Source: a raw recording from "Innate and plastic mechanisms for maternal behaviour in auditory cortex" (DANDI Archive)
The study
Isolated mouse pups emit ultrasonic distress calls. The authors imaged calcium in excitatory or inhibitory neurons of the auditory cortex of female mice (mothers, pup-naive virgins, co-housed virgins) while playing tones, pup calls, and calls made faster or slower by changing the interval between syllables.

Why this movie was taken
It is one of many recordings collected to compare cortical responses between females with different pup experience. This is a lactating mother (C57BL/6), left auditory cortex in vivo, two-photon imaging of excitatory neurons. One grey panel: a cell brightens as its calcium rises with firing. The indicator is not named. Tempo-morphed calls were played, but sound times are not stored, so no brightening can be tied to a particular call. The clip is 59.14 s (232 frames, about 3.9 per second), cut from raw frames 1326-1559 of 2020 and not chosen for its content; it may be uneventful. Each frame is a running mean of 3 (0.8 s), lightly smoothed, which blurs fast changes. Contrast is fixed within this movie only; motion and bleaching are uncorrected. Scale unknown; the view may be rotated or mirrored.

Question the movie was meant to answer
Do excitatory neurons in a mother's auditory cortex respond to pup calls of different tempo, and if so which cells, and how?

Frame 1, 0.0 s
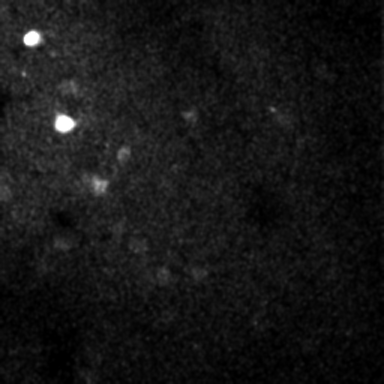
Excitatory neurons of this mother's left auditory cortex carry a calcium indicator. When such a neuron fires, voltage-gated channels admit calcium, the indicator binds it and the soma brightens; pumps and buffers then clear the calcium over roughly a second, so brightness follows recent spiking with a lag. Sound reaches these cells through the thalamus and local circuits, and inhibition normally keeps their firing sparse. The experiment asks whether changing the gaps between pup-call syllables changes which neurons fire, and how strongly. Call times are missing here, so I can follow activity but not assign it to a call.

At the start, most of the network looks quiet: a handful of somata stand only slightly above the diffuse glow, which probably comes from neuropil and out-of-focus cells. One small cell has a brighter rim around a dimmer centre, as expected if the indicator stays out of the nucleus, and an irregular neighbour is moderately bright. Two compact somata are saturated. They may be firing, but heavy indicator expression or chronically high calcium in an unhealthy cell would look the same; only a later fall would argue for activity. The dark patches are probably blood vessels, or their shadows.

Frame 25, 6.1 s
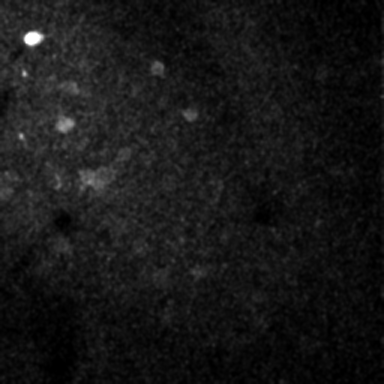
The second saturated soma was probably finishing a burst of firing. Its core stays clipped until 2 s, then falls steadily to a moderate level, as expected when pumps and buffers clear calcium once spiking slows. This argues against chronic calcium overload in that cell. The fall takes longer than the one second I suggested earlier, perhaps because a long burst loads more calcium or some spiking continues. The upper soma varies too: its saturated core shrinks from about 3 s, is almost gone at 4.6 s and is fully back by 5.4 s while its neighbours hold steady. It was therefore probably clearing calcium and then firing again.

Firing is not shared equally across the network. A previously invisible neuron peaks near 1.3 s, dims, peaks again near 3.3 s and fades to a faint ring, so it probably responded twice, while the rim-bright cell dims early. From about 5.5 s the irregular patch spreads into a broader glow, and bright specks and a short curved process brighten nearby. The surrounding somata keep their places and outlines, so these are more likely active dendrites or axons than structures moving into focus.

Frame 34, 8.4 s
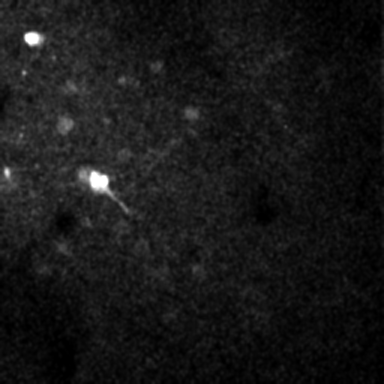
Two touching neurons become active one after the other, and the second far more strongly. The irregular patch I described earlier now resolves into at least two cells. The first forms a bright ring by 6.9 s, the cytosolic pattern expected around an indicator-free nucleus, and is fading by 8.4 s. As it declines, its neighbour brightens from about 7.7 s and saturates by 8.2 s, probably firing a burst. A process lights up with this soma, probably a dendrite where back-propagating spikes open calcium channels. The half-second offset does not show that one cell drove the other; shared input with different timing would fit too.

Other elements take part. The small neuron that peaked twice earlier peaks again near 6.7 s, two specks peak near 7 s and decay in place, and the diffuse neuropil glow rises by about a tenth near 6.5 s. A compact structure at the field edge brightens from 7.7 s. Quiet somata and tissue texture do not change, so this is better read as a brief coordinated rise in processes and a few cells than as a focal shift. In visual cortex, neuropil calcium reflects the pooled activity of many axons and dendrites [PMC5519560]. Most somata stay quiet, consistent with sparse firing.

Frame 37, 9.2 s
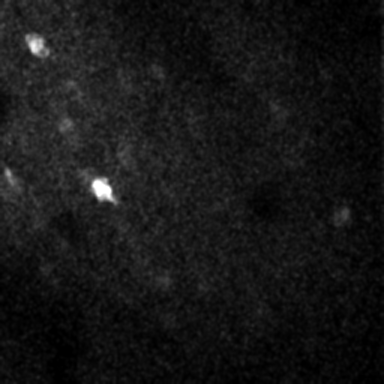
The brain has probably been jolted sideways by about a soma's width, with some change of depth as well. The upper soma and the burst soma each gain a second body offset in nearly the same direction, and the structure at the field edge stretches into a streak that way. One cell recorded at two positions and merged by the three-frame average would look like this, so the added bodies are probably copies rather than other neurons. Several faint somata also vanish, however, and a ring-like cell appears in the far, previously empty part of the field. A sideways move alone would not do that, so the plane has probably shifted too. Body movement pushing the brain is a likely cause, but I cannot see it.

The jolt begins at about 8.7 s, after the burst soma and its process had already brightened in still tissue. It therefore does not undermine the burst I described at 8.4 s, and the soma stays saturated through it, so its calcium is probably still high. The upper soma's loss of saturation is different: it coincides with the displacement, which spreads its light, and so cannot be read as falling calcium.

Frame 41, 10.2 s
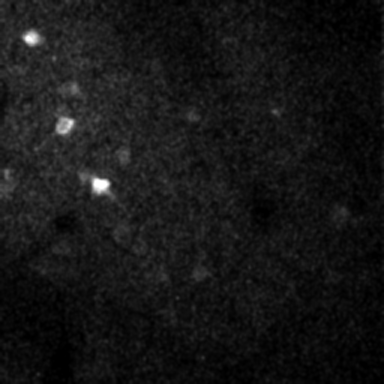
A neuron lying between the upper bright cell and the saturated one is probably starting to fire as the tissue settles after the jolt. It brightens as a diffuse patch until 10.0 s, and by 10.2 s it is a crisp ring with a dark centre, the cytosolic pattern around an indicator-free nucleus, with a faint neurite probably leading away. It sits where the lower soma was saturated at the start, so it is probably the same neuron. It is already nearly twice as bright as just before the jolt, whereas faint somata nearby at most regain their earlier brightness. Spiking would raise its calcium this quickly; the sharper outline probably owes something to the tissue coming to rest.

The upper soma becomes compact in the same step and loses its second body, as expected once shifted copies drop out of the average, while the distant ring-like cell fades. The saturated neuron's process lengthens by 9.7 s and then dims, and its saturated area shrinks, through defocus or falling calcium. If the new ring decays while its neighbours hold their shape, firing becomes the better explanation.

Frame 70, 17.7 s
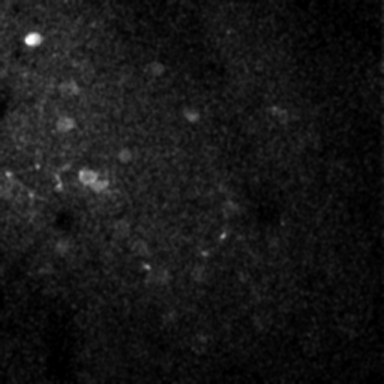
The firing that probably lit these two neurons has largely subsided. The ring cell stays bright to 11.5 s, then dims over several seconds without leaving its place, while the faint soma above it persists. That was the test I set at 10.2 s, so firing followed by calcium clearance now explains much of its signal, though its blurring centre suggests some focal drift. The formerly saturated neuron also declines until 16.4 s. A smaller soma between them and the quiet far field peaks later, near 13.3 s, and fades, probably a brief response of its own, and the upper soma brightens again near 13.6 s, so the cells do not share one time course.

By 17.7 s the saturated neuron's partner has become a crisp ring and outshines it, while beaded neurites and specks light up in separate places and the upper soma saturates again. Quiet somata and the tissue texture scarcely change from 16.4 to 17.7 s, so input shared by several cells and processes explains this better than a depth shift. The short curved process is the one that lit near 6 s, so the same neurite has probably been active twice.

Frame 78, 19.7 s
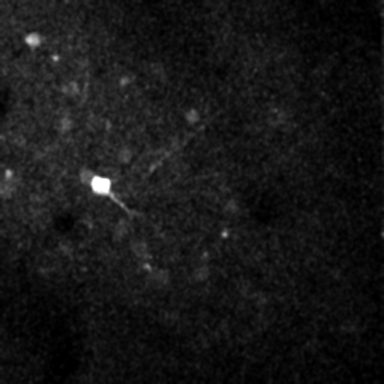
One neuron of the touching pair has very probably fired a strong burst. Both cells are dim and about equal at 18.7 s. By 18.9 s the one on the process side brightens, and by 19.5 s it is saturated and stays so to 19.7 s, while its partner, the crisp ring of 17.7 s, fades. Focus alone explains this poorly: the cell was already in view, and most nearby somata keep their places and only modest brightness as it rises. The averaging blurs the onset, so calcium may have climbed faster still.

The process extending from this soma lights up with it, as it did at 8.4 s and as expected if back-propagating spikes open calcium channels in a dendrite. The partner peaked about a second earlier, near 17.9 s, and it also led near 7.4 s; two such sequences are too few to show that one drives the other.

The tissue slips sideways briefly at 17.9–18.4 s but has settled before this rise. The curved process fades by then, whereas bright beads beyond the pair persist to 19.7 s. A faint oblique neurite later appears, with no visible link to the firing cell.

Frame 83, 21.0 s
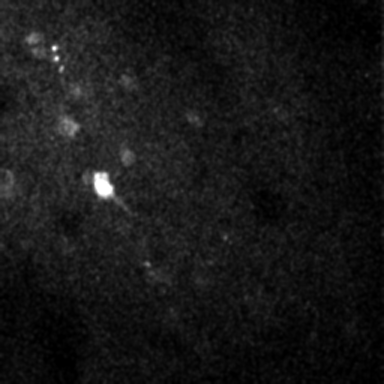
The neuron that burst is probably still loaded with calcium: its soma stays saturated throughout, although clipping hides whether it is still spiking or slowly clearing. From about 20.5 s the tissue moves again, largely sideways. The upper soma shows a second body, the bursting cell gains a lobed part, and the bright speck below the upper soma becomes two, then three. One object caught at successive positions and kept by the three-frame average would explain each of these, so the extra bodies are probably not separate cells. The fine neurites fade and the bursting cell's process blurs, so some depth change may accompany the slip.

The ring cell of 10.2 s, between the upper and bursting somata, brightens last. By 21.0 s its signal is about twice its level before the movement, while quiet somata nearby only dim or hold. A sideways slip alone would not add light, so it may be firing again. It also brightened just after the 9.2 s jolt, so activity that accompanies the animal's movement and a change of focus both remain possible. Decay once the tissue is still would favour firing.

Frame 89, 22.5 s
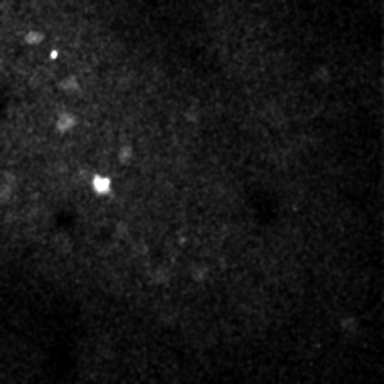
The ring cell very probably fired. Its signal peaks near 21.5 s at about three times its level before the movement, then falls by roughly a third by 22.5 s, staying in place after the tissue settles at 21.8 s. That is the decay I asked for at 21.0 s, and calcium clearance after a burst explains it better than focus. Its outline shrinks from a broad, mottled patch to a crisp ring around its nucleus as the movement stops, then softens.

The burst neuron probably still holds high calcium: its soma stays saturated three seconds after it first clipped, while its process fades and shortens from 21.5 s. A thin dendrite can clear calcium faster than a soma because it has more membrane per volume, but drifting out of the plane would look the same, and clipping hides any slow fall in the soma.

The three specks close into one compact, saturated spot that then holds its place, so this was one object copied while the brain shifted sideways; the upper soma's second body and the burst cell's extra lobe were probably copies too. A fainter soma beyond disappears, so some depth change probably accompanied the shift.

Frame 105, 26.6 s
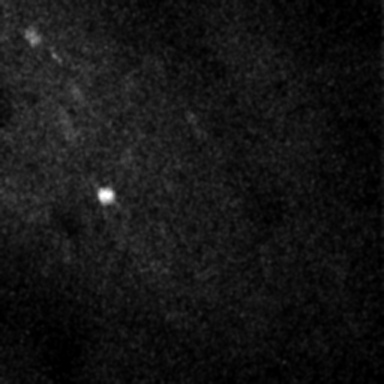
The upper soma probably fires a burst of its own. Modest at 23.8 s, it saturates by 24.6 s and shows a short process, probably a dendrite, while most nearby somata keep their places and brightness. That selectivity fits spike-driven calcium entry better than a shift of the whole tissue. It is fading by 25.9 s, as expected when clearance overtakes spiking. The compact spot beside it weakens over the same period, so the two do not share a time course.

The earlier burst neuron stays clipped through 25.9 s, more than six seconds after it first saturated, so it has probably kept spiking. Its process returns at 23.3–23.8 s while the soma stays clipped, so the fading I noted at 22.5 s was probably a plane change more than fast dendritic clearance.

By 26.6 s the brain has moved again: the burst soma is displaced, and the spot and faint somata smear along the same oblique direction. The final dimming of both bright somata therefore cannot be read as calcium clearance alone.

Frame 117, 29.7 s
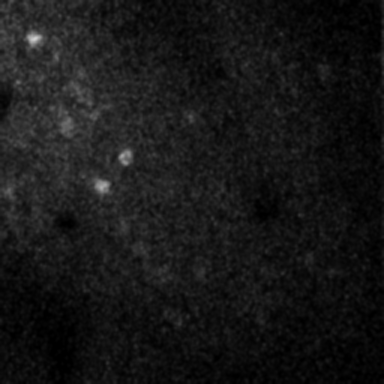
The long burst has probably ended. The burst neuron loses its saturation by 27.1 s and is only moderately bright from about 28 s, as expected if spiking slowed and calcium was being cleared.

Repeated sideways jolts complicate the view. The second body beside the upper soma at 27.1–27.6 s and the one beside the burst cell at 28.7–29.2 s are offset in the same direction, by about a soma's width. They are therefore probably single cells caught at two positions by the three-frame average, and neither need be another neuron. The one body left at 29.7 s sits where the burst soma sat before the jolts, not where its partner sat, so it is probably the burst neuron with much of its calcium cleared.

The soma between the upper cell and the pair, the ring cell of 10.2 s, brightens modestly to 28.2 s, then fades. A small neuron on the pair's far-field side, at the place that peaked near 13 s, is faint until 29.2 s and becomes a crisp ring by 29.7 s. It may have begun firing, but fine neurites sharpen in the same step, so depth change is equally plausible; decay in place would favour firing.

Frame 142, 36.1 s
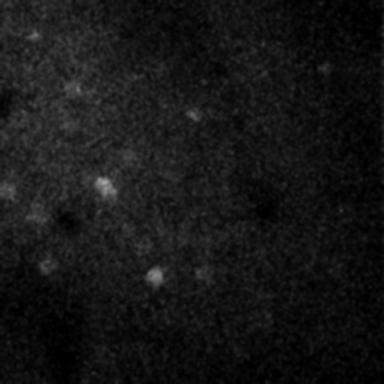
The burst neuron of the touching pair very probably fires again. After a dip at 30.7 s, when the tissue shifted, it is moderately bright at 31.7–32.8 s, saturates from 33.5 to 34.6 s and is declining by 35.3 s. It lies where that neuron fired from 19.5 s, and its short process, probably the same dendrite, leaves on the same side; the partner's place stays dark. Nearby somata stay modest and in place, so calcium entry explains this better than focus. The diffuse neuropil glow also rises by about 10–15% across the field near 33.5 s, so the burst probably falls within a wider rise in network activity.

The small ring cell dims steadily from 30.7 s and is almost gone by 36.1 s, near its original place. This is the decay I asked for at 29.7 s, so firing then clearance gains weight, although the 30.7 s shift contributes. The upper soma also fades.

By 36.1 s the burst cell shows a second body, probably a copy from another sideways jolt. A soma beyond the pair brightens sharply and a fainter ring appears past the dark vessel-like patch. A jolt would not light somata selectively, so both may be firing, though focus could contribute; slow decay in place would support firing.

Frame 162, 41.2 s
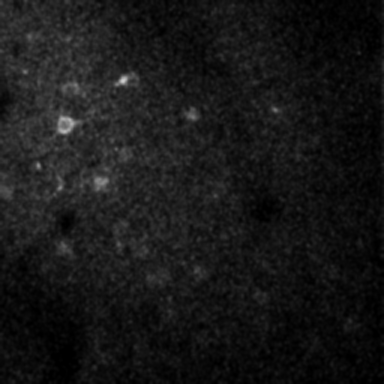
The soma beyond the touching pair had probably been firing and is now clearing its calcium. It stays bright at 36.9 s, dims through 37.9 s and is only a faint patch by 39.4 s, near its original place. This is the slow decay I asked for at 36.1 s, although its spreading outline suggests some defocus. The pair's burst neuron settles to a moderate level without further saturation, and from 37.9 to 40.5 s the network is mostly quiet. The tissue slides back sideways near 40 s.

By 41.2 s several elements light up together. A neuron that had been only a faint diffuse patch appears as a crisp, bright ring around its nucleus with a tapering process, probably a dendrite. It sits where the lower soma was saturated at 0 s and ringed at 10.2 s, so it is probably the same neuron. A compact bright body with a fainter ring cell beside it, specks and a short curved neurite appear in the same step, and the neuropil glow rises. Two of the specks and the curved neurite recall those at 6 and 17.7 s. Quiet somata change little, so shared input recruiting these cells and neurites fits better than a depth shift. Decay in place would support that.

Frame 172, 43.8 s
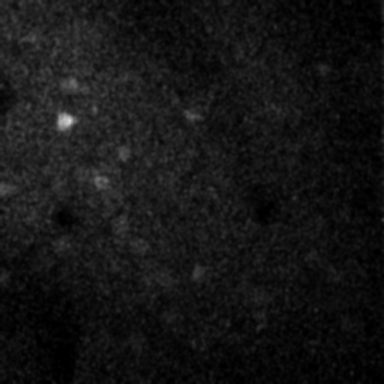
The neuron that appeared as a ring at 41.2 s very probably fires a strong burst. Its cytosol saturates from 41.5 to 42.8 s, with a darker nucleus still showing at 42.2 s, while nearby somata keep their places and modest brightness, so calcium entry explains the rise better than focus. The ring was probably already the start of the burst, and this is probably the third strong burst at this site, after those near 0 and 10.5 s.

Two processes brighten with the soma, a long one toward the quiet far field and a thinner one from the opposite side. With the angular soma, this suggests a pyramidal cell whose dendrites admit calcium as spikes back-propagate.

The processes fade by 42.5 s, and by 43.0 s the soma is dimmer, mottled and no longer ringed. Clearance probably contributes, but losing the dark nucleus suggests the plane has also moved slightly.

The compact bright body and the specks dim steadily in place after peaking near 41.5 s, before that change. That is the decay I asked for, so they were probably active in the same event and are clearing calcium too.

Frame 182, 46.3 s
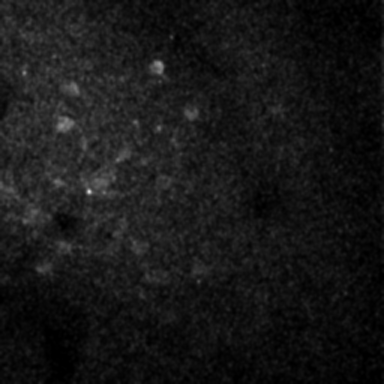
The brightest soma, probably the neuron that burst at 41.7 s, is most likely clearing calcium. It fades in place from 43.8 s to about 45.1 s without any sign of renewed spiking, while nearby somata stay modest. That gradual decay supports firing as the source of its signal. From 45.6 s its angular outline becomes rounder, then patchy, so later dimming cannot be credited to clearance alone.

A second group of elements is probably becoming active together. A neuron on the edge of the quiet field, barely visible from 44.5 s, brightens from 45.8 s into a rounded soma with an uneven rim. It lies where a small neuron responded repeatedly between 1 and 7 s, so it is probably the same cell. Fine specks appear in separate parts of the field, including a compact spot beside the touching pair that is faint at 45.8 s and bright by 46.3 s, probably a varicosity or a neurite crossing the plane. The pair's own cell spreads into a diffuse glow, and the neuropil rises by about a tenth. Quiet somata keep their places and brightness, so a brief shared input explains this better than a depth shift. Slow decay in place would support firing in the edge neuron.

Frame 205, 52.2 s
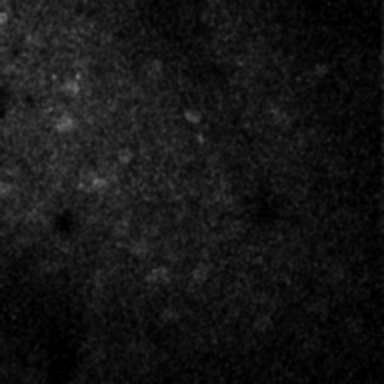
The excitatory network is now in a mostly quiet stretch: no soma saturates and no large burst appears over nearly six seconds, consistent with sparse firing. The neuron at the edge of the quiet field dims in place from 46.3 s and is almost gone by 49.2 s. I asked for this decay at 46.3 s, so firing followed by calcium clearance gains weight. The bright spot beside the pair fades with it, down to background by about 48 s, as a calcium signal in a neurite would.

The probable burst neuron of 41.7 s stays moderately bright to about 50 s and then softens. That is too slow for clearance of one burst alone; low-rate firing or a high resting signal probably sustains it.

A smaller coordinated event follows. The edge-of-field neuron brightens again at 50.4–50.7 s, probably a weaker second response. A body at the opposite margin of the field peaks near 51 s and has lost most of its signal by 52.2 s, two specks appear, and the neuropil rises slightly. Quiet somata stay in place, so shared input is more likely than movement, although a body cut by the field margin is hard to judge.

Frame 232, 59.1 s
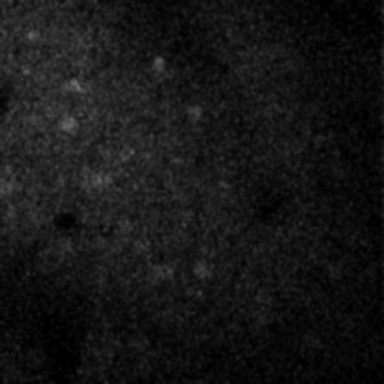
The neuron that burst at 41.7 s probably fires again, more modestly. At 53.3 s it brightens into a crisp ring around its nucleus, peaks near 53.8 s at almost three times its level at 52.2 s, stays bright at 54.5 s as the dark centre fills in, and falls back to a moderate level by 55.8 s without leaving its place. The upper soma, nearly dark for many seconds, brightens with it at 53.3–53.8 s and fades over the following seconds. Other somata change little as these two rise, so firing, perhaps to shared input, explains most of the signal. The sharp ring and the loss of the two specks suggest a small depth change too.

A neuron just past the dark vessel-like patch appears by 54.5 s, stays clear to about 56.5 s and fades until 57.9 s, probably a weaker, later response. No soma saturates.

At 59.1 s the small neuron at the edge of the quiet field, which responded near 46.3 s, is brightening again as the tissue slips sideways; the clip ends before decay could test firing.

Overall, individual neurons became active sparsely and mostly at different times. Without call times, and with this much movement, the clip cannot show tempo selectivity.

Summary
Excitatory neurons report their firing here through calcium: spikes open voltage-gated channels, calcium binds the indicator, and pumps and buffers then clear it. Inhibition probably keeps the firing sparse. Most activity comes from a few neurons that fire repeatedly. The lower soma is saturated at 0 s, ringed at 10.2 s, brightens near 21.5 s, saturates with two processes at 41.7 s and responds weakly at 53.8 s; by position these are probably one neuron. The burst cell of the touching pair, with a probable dendrite, brightens at 7.7 s, saturates from about 19.2 to 26 s and again near 34 s. Its partner brightens about 0.5–1 s before it near 7.4 and 17.9 s. The upper soma is active at the start, near 17.7 and 24.6 s, and weakly at 53.5 s. A small neuron at the edge of the quiet field responds at 1.3, 3.3, 6.7, 46.3 and 50.5 s. Several responses decay in place with time constants of about 1–2.6 s, as calcium clearance and indicator kinetics would produce. Jolts near 9, 21, 27–30 and 36 s, largely sideways, copy cells in the three-frame average and can mimic extra neurons.

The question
Not answered. The movie shows that some excitatory neurons in this mother's auditory cortex were very probably active, sparsely and repeatedly. The best evidence is selective brightening while neighbours stayed steady, at 7.7–8.2, 18.7–19.5, 32.8–34.1 and 41.2–41.7 s. Without call times, none of it can be assigned to a pup call, still less to a tempo; spontaneous firing would look the same. In another recording of this mouse, made during pure tones, the same field is visible and the upper and lower somata saturate repeatedly there too, so their strong activity is not special to call sessions. Movement, clipping and averaging also blur onset, amplitude and cell identity. One female cannot show an effect of motherhood. Tempo tuning needs repeated trials aligned to sound times, with motion corrected.

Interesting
1. Strong signals recur at a few sites: the lower soma's (0, 10.5, 21.5, 41.7, 53.8 s) and the pair's burst cell's (8, 19.2–26, 34 s). These neurons could be unusually excitable, broadly sound-responsive or strongly expressing the indicator. I am fairly sure of the sites and moderately sure of cell identity. Volumetric imaging with a structural marker, with and without calls, would test this.

2. Several moments look coordinated. Near 6.5, 33.5, 41.3 and 46.3 s the neuropil rises by roughly 5–15% in separate regions as somata, and on most occasions specks and fine neurites, light up, while quiet tissue hardly changes. Neuropil calcium pools the activity of many axons and dendrites [PMC5519560], so this may be shared input, perhaps sound-driven; spontaneous network events would look alike. Other bursts, such as those at 10.5 and 24.6 s, come without such a rise. Confidence is moderate. Sound times across repeated trials would decide.

3. The pair's burst cell stays clipped for over six seconds, longer than its later response takes to clear. Sustained spiking, perhaps through a call series, is possible; slow calcium handling or indicator saturation are alternatives. Confidence is moderate. Simultaneous cell-attached recording would distinguish them.

